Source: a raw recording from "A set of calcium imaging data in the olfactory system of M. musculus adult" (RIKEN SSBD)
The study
In vivo two-photon GCaMP imaging (Olympus FV1000) of sensory neurons, their axon terminals in olfactory bulb glomeruli, and mitral/tufted cells. The experiments compare activity during nasal airflow and during odors at several dilutions.

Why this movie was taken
It is one trial of a concentration series that includes octylamine, 'Pna' (probably phenethylamine) and no-odor blanks. The mouse is alive and tracheotomized, with artificial sniffing at one cycle per 0.6 s (inferred). GCaMP3 reports calcium in mitral/tufted cells, probably their dendrites in glomeruli (inferred). The odor is octylamine 1:100, read from the file label. Stimulus times are not recorded; odor onset at about 55 s is only inferred from other trials of the series, and its end is unknown. Both panels show the same 509 x 24 µm strip. Top: gray fluorescence, lightly smoothed. Bottom: dF/F against the mean of 48-53 s, blurred by 4 µm: black no change, red +30%, yellow +80%, white +150% or more, blue -25%, cyan -50%. There are 207 frames, 0.106 s apart, each the mean of 3 scans, covering 48.0 to 69.8 s of a 73 s recording. There is no motion or bleaching correction, so shifts or drift can mimic signal.

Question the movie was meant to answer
Does fluorescence along the strip change around the inferred odor time or with the sniff cycle, and if so where, when and in which direction?

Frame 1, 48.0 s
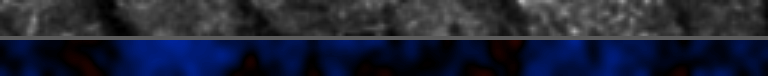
The strip probably crosses a row of olfactory bulb glomeruli: finely textured neuropil patches, mostly some 65-100 µm wide, are separated by darker gaps that probably hold periglomerular cell bodies, glia or vessels. Each glomerulus normally gathers axons from sensory neurons expressing one odorant receptor. They release glutamate onto the apical tufts of mitral and tufted cells, while periglomerular and short-axon cells inhibit this exchange. GCaMP3 brightens as calcium enters those tufts through glutamate receptors and voltage-gated channels, so it reports local excitation, smoothed over hundreds of milliseconds.

In other work, airflow alone can drive sensory neurons, partly through their mechanical sensitivity, giving mitral/tufted cells a sniff-locked rhythm before any odor arrives. Here artificial sniffing every 0.6 s should supply that rhythm, and octylamine will test which glomeruli add excitation, lose it through inhibition, or shift their timing.

At this moment, before the inferred odor, the tufts are near rest. Two broad territories, one in the second glomerulus-like patch and one in the brightest patch, sit modestly below their own 48-53 s average, while the rest barely departs from it. Calcium there is probably in a trough between sniff-driven rises, although one frame cannot separate this from slow drift or a focus shift.

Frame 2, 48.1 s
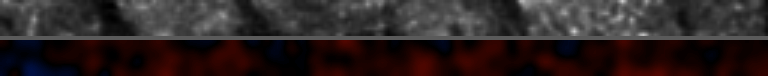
Most glomeruli now sit slightly above their 48-53 s average, including the two that were below it 0.1 s ago, so slow drift is an unlikely explanation for that earlier dip. If the change is calcium, one pulse of airflow is probably exciting sensory neurons of many receptor types together. Their terminals would release glutamate onto many mitral/tufted tufts within the same part of the sniff cycle, and calcium would enter as the tufts depolarize.

The glomerulus at one end of the strip does not join in: part of it falls a little below average. That could reflect weaker airflow drive, later timing or local inhibition.

The swing is modest, about 15% in the second glomerulus and 10% or less elsewhere, so a brief tissue movement from breathing or pulse must also be considered. A repeat every 0.6 s would favour sniff-locked input, though movement locked to the sniff could mimic that too.

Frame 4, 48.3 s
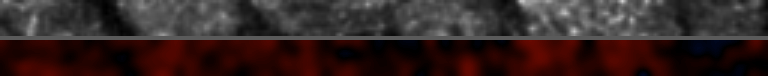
The broad rise crests at about 48.2 s and is already fading by 48.3 s, as expected if one airflow pulse briefly depolarized many mitral/tufted tufts. The second glomerulus and the brightest one, the two that had dipped at 48.0 s, gain most at the crest, so they are probably the most strongly modulated here. They and the first glomerulus stay modestly raised while the fourth falls back closer to baseline.

The first glomerulus, below average at 48.1 s, has now joined the rise, which favours later timing over absent drive. The glomerulus at the opposite end, raised early, has slipped back to about average. Sensory input and periglomerular inhibition may therefore peak at different sniff phases across glomeruli, though these differences are near frame-to-frame noise.

In the second glomerulus the crest is even across the interior, about +12%, and weakens toward its borders, and the tissue holds its position to within about 0.1 µm. That fits calcium entering the whole tuft better than a sideways slip, which would act most at edges; a small focus change is harder to exclude.

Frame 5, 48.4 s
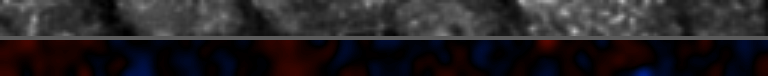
The broad rise has ended. By 48.4 s most tufts are back near their average, with small patches above and below it, so the raised phase lasted roughly 0.3 s, about half an artificial sniff. If it was calcium, sensory terminals have probably stopped releasing glutamate as airflow passed its excitatory phase, and pumps are clearing calcium from the tufts, perhaps helped by periglomerular inhibition.

The return is uneven. The second glomerulus, among the most raised, falls partly below average, while one side of the third and, weakly, the first stay up. The first also rose late, which fits a later phase there, though these differences remain close to noise.

The fall takes about 0.2 s, which GCaMP3 can follow: its calcium unbinds with a half-time near 130 ms at body temperature [PMC4630588]. Bright spots keep their places, arguing against a sideways shift, although a small focus change could still contribute. A sniff-locked signal should crest again near 48.8 s.

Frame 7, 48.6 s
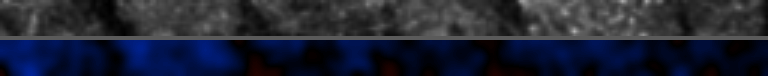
The tufts have entered a broad low-calcium phase, probably the interval between airflow pulses when sensory terminals release less glutamate and pumps, perhaps with periglomerular inhibition, let calcium fall. By 48.5 s nearly the whole strip is modestly below average, deepest in the second glomerulus, with the brightest also clearly down. These two also dipped at 48.0 s, so a trough returning after about 0.5-0.6 s fits the 0.6 s sniff cycle, though one repeat is thin evidence.

By 48.6 s the fourth glomerulus and the brightest are partly returning to average, parts of the third have reached it, and the second stays low. The first, only weakly reduced at 48.5 s, has now fallen further. Having also risen late and stayed up late, it probably follows the rhythm at a later phase, which supports the timing differences suspected earlier.

The step down to 48.5 s, about 10% in the second glomerulus, continues a fall that began at 48.2 s. Its pace suits GCaMP3 tracking a pause in input, and the tissue does not move sideways; a sniff-locked focus change remains possible.

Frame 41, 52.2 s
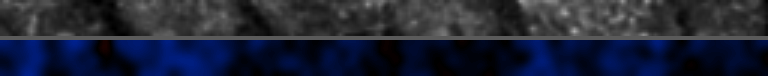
The mitral/tufted tufts are still following what is probably the airflow rhythm, with no sign of an odor response. Across the latest cycle they go from a trough at 51.6 s to a broad crest at 51.8-51.9 s and back to a trough by 52.1-52.2 s. Crest and trough each return about 3.6 s after their earlier counterparts, or six 0.6 s sniffs, at similar modest size. This strengthens the case for sniff-locked sensory drive, with calcium cleared between pulses.

The second and brightest glomeruli again sink deepest. The timing differences repeat too: the first glomerulus is still partly low at 51.7 s as the third and fourth rise, and it outlasts the second at 52.0 s, while the far-end one falls early, at 51.9 s. Over repeated cycles the first lags the second by about 50-70 ms, so this is a stable phase difference. Receptor-specific airflow sensitivity or local inhibition could set it; in other mice, tufted and mitral cells also lock to different sniff phases [PMC7378796].

The swing is largest inside glomeruli and smallest in the gaps between them, with no sideways shift above about 0.1 µm, so movement is unlikely to be its main source; a slight focus change in step with the sniff is still possible.

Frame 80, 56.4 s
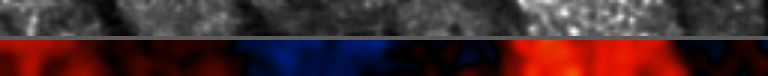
Octylamine has probably reached the nose: two glomeruli now add excitation beyond the airflow rhythm. At 55.7-55.8 s the strip was still in its ordinary trough. The first glomerulus then rises from 55.9 s, averages about +30% at 56.0-56.1 s, with one bright process higher, and is fading by 56.4 s. The brightest gains only modestly with the broad crest at 56.0 s, then reaches about +30% at 56.4 s, just as the rhythm should be leaving its trough.

Their sensory neurons probably carry receptors that bind this amine, releasing enough glutamate to drive strong calcium entry into the mitral/tufted tufts. The brightest starts about 0.4 s after the first, at the beginning of the following sniff, so its inputs may have needed a second breath of odor to reach threshold; different receptor affinity or early inhibition could also separate the two. Both rises stop near glomerular borders, and their bright processes and spots brighten in place, so movement alone is unlikely.

In the blank trial of this series the first glomerulus also gives a small transient near this time, about half this size, so a flow or valve change could contribute to its first pulse. The third glomerulus stays below average at 56.3-56.4 s, but lateral inhibition cannot yet be told from its normal trough.

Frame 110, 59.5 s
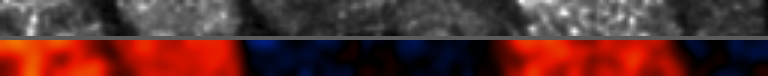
Octylamine excitation first surges across several glomeruli, then settles into a glomerulus-specific pattern that still rides on the airflow rhythm. The brightest glomerulus climbs to about +75-80% at the crests of 56.6 and 57.2 s, and the second joins at 56.5 s and reaches about +50%. Within the next second both lose much of this: from 58.3 s the crests are only +20-35%, with troughs near +5%. The far-end glomerulus flares to about +20% at 56.6 s and the fourth more weakly; both are back near or below average by 57.9 s. The first does the opposite, its crests growing from about +35% to nearly +50% by 59.0 s, with GCaMP3 summing successive pulses.

Sensory neurons of the brightest and second glomeruli probably adapt, or recruit presynaptic inhibition, after the first strong pulses; in other work, glomerular glutamate input often turns from sustained to adapting as odor concentration rises [PMC8059884]. The brightest peaks in step with the sniff, so its late start reflects recruitment on the second sniff, not a different phase.

The third glomerulus stays below average throughout, and the fourth joins it from about 57.3 s, both with a shrunken rhythm even at the crest. Lateral inhibition or reduced glutamate release could do this; in that same work, suppressed mitral/tufted calcium was nearly always matched by less glutamate. The far-end and fourth glomeruli also rise in the blank trial, so their early flares may not be octylamine responses.

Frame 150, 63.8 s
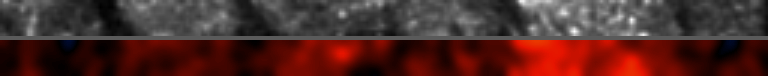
A second surge of excitation sweeps the strip as the first glomerulus loses its drive, probably because octylamine is now being turned off and washing out. Until 61.5 s the pattern is steady: the first glomerulus crests near +45-50%, the second near +30% and the brightest creeps from about +30% to +40%, while the third and fourth stay low. From 61.9 s the first then falls pulse by pulse to baseline at 63.0 s. Over the same sniffs the brightest jumps to about +70-75% at 62.0-62.6 s and the second to about +40%.

At 62.5-62.6 s the third and fourth glomeruli spring from below average to about +15-20%, joined by the far-end one near +20%. Their release within one or two sniffs of the odor's apparent end shows that the deficit at 59.5 s was reversible, favouring inhibition or withheld glutamate during odor over drift. In the third, one compact spot, perhaps a dendrite or small cell body, brightens more than its surroundings.

Falling odor could pass back through a concentration that excites the brightest and second glomeruli more strongly than the full dose did, as the rising odor did at onset; rebound from inhibition, or a change of airflow at the valve, could add to it. By 63.5-63.6 s the surge is fading: the first and second dip below average, the brightest touches about +8% and crests again near +23%, and the third still crests at +14%.

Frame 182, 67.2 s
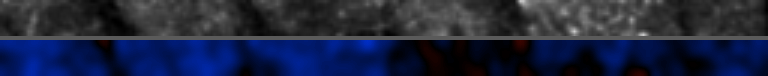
The octylamine excitation has now ended in the brightest glomerulus as well, leaving its mitral/tufted tufts with little more than the airflow rhythm. Its crests fall from about +23% at 63.8 s to +14% at 64.4 s and then hold near +10% from 64.9 to 66.7 s; by 67.2 s most of it is slightly below average in the trough. Residual amine has probably cleared, so sensory terminals no longer add glutamate beyond each airflow pulse.

The second glomerulus briefly overshoots downward: its troughs reach about -15% at 64.7 and 65.3 s, and its crests sink to about +3% before recovering to +7% by 66.2 s. Receptor adaptation, weaker transmitter release or lingering inhibition could leave it under-driven for a couple of seconds after the odor.

The rhythm itself survives, with broad troughs at 66.5 and 67.0-67.2 s. The glomeruli drift apart, however: the third loses its crest, from about +14% at 63.8 s to just below average at 66.8 s, and the far-end one follows, while the fourth crests a little higher, about +12%. Opposite changes side by side cannot be uniform bleaching. Slow changes in inhibition or sensory drive could cause them, but local focus drift remains possible.

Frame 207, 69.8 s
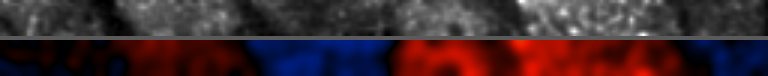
The mitral/tufted tufts are back on the airflow rhythm, but its strength now differs between glomeruli. The second, fourth and brightest crest at 69.2 s, sink by 69.5 s and crest again at 69.7-69.8 s, matching one 0.6 s sniff, so sensory terminals probably still release glutamate with each pulse. The first remains low at 69.6 s, when the fourth is already recovering, and reaches average only at 69.8 s, again fitting a later phase.

Over the last few sniffs the brightest and fourth glomeruli grow, from crests of about +12-14% at 67.3 s to about +18% at 69.1 s, with bright processes higher, yet the brightest still returns to about average in the trough. Airflow pulses are therefore driving these tufts somewhat harder than before; lingering after-effects of the odor, or slow release from inhibition, could raise the gain. The fourth's rise spares a dark hole, probably an unlabelled cell body or vessel, as expected if calcium enters the surrounding tufts.

The third and far-end glomeruli stay below average throughout, and their rhythm is also smaller than it was before odor. A weaker rhythm as well as a lower mean fits reduced drive or lasting inhibition, though local focus drift could mimic it; uniform bleaching could not, since neighbours brighten.

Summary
Airflow through the nose probably excites sensory neurons of many receptor types. Their terminals then release glutamate onto mitral/tufted tufts in glomeruli, where GCaMP3 reports calcium entry. Before odor (48.0-55.8 s) the tufts showed a steady 0.6 s rhythm, strongest in the second and brightest glomeruli and about 50-70 ms later in the first than in the second. Octylamine probably arrived just before 55.9 s. The first glomerulus rose at once and its pulses grew from about +30% to +50% by 60.3 s. One sniff later the brightest surged to nearly +80% and the second to about +50%, then both sagged to crests of +20-35% by 58.3 s, while the third and fourth sank slightly below average. From 61.9 s the first fell to baseline over about 1 s, probably as odor stopped. In those same sniffs the brightest and second surged again (about +75% and +40%), and the third, fourth and far-end glomeruli jumped to about +15-20%. This had largely faded by about 64.5 s, and the second briefly dipped below its earlier rhythm. By 69.8 s the rhythm continued, growing in the fourth and brightest, while the third and far-end glomeruli stayed below average.

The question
Yes, fluorescence changes both at the inferred odor time and with the sniff. The increases from 55.9 s in the first, and from 56.4 s in the brightest and second, are abrupt, confined to glomeruli and much larger than the rhythm. The sniff-cycle change is present throughout, about 8-20% from trough to crest before odor. It is strongest inside glomeruli, comes without a sideways shift above about 0.1 µm, and rises and falls as the large odor pulses do, so calcium is the better reading, though a locked focus change cannot be fully excluded. Decreases in the third and fourth during odor reverse within one or two sniffs at its end, so they are probably real loss of drive or inhibition. Percentages are the displayed ones; because detector offset was not removed, true changes are probably larger.

Odor causation still has limits. The blank trial of this series is not flat: the third, fourth, far-end and brightest glomeruli rise between about 55.6 and 62 s, and the first gives small transients at the switches. Residual odor or altered airflow may explain that. The second glomerulus's response, the sustained response of the first and the fast twin surges of the brightest do not appear in the blank, so they are the safest octylamine signals.

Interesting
1. The brightest and second glomeruli responded most at odor onset and again at offset, with a weaker response between. Concentration may pass twice through a range that drives them best, while the full dose adapts or inhibits them. The same brightest glomerulus, given 'Pna', stays near its peak for seconds at 1:2700 and 1:8100 but sags early at 1:100, which fits. Confidence is moderate. Imaging sensory terminals with a measured odor concentration would separate adaptation at the input from inhibition in the bulb.

2. The first, third and fourth glomeruli have airflow rhythms of similar size, yet the first is strongly excited by octylamine and the other two are slightly suppressed. Airflow drive therefore does not predict odor response here. Confidence is moderate from one strip; many glomeruli, odors and flow rates would test it.

3. During 'Pna' 1:100 the third glomerulus loses nearly all its airflow rhythm, which returns afterward, while the second and fourth keep theirs. Strip-wide movement could not switch off one glomerulus, so this supports a neural rhythm that odor can silence. Whether sensory terminals or local inhibition do it is unknown; GABA receptor block with glutamate imaging would tell. The late fall of the third glomerulus in the present trial is less certain, since local focus drift could mimic it.

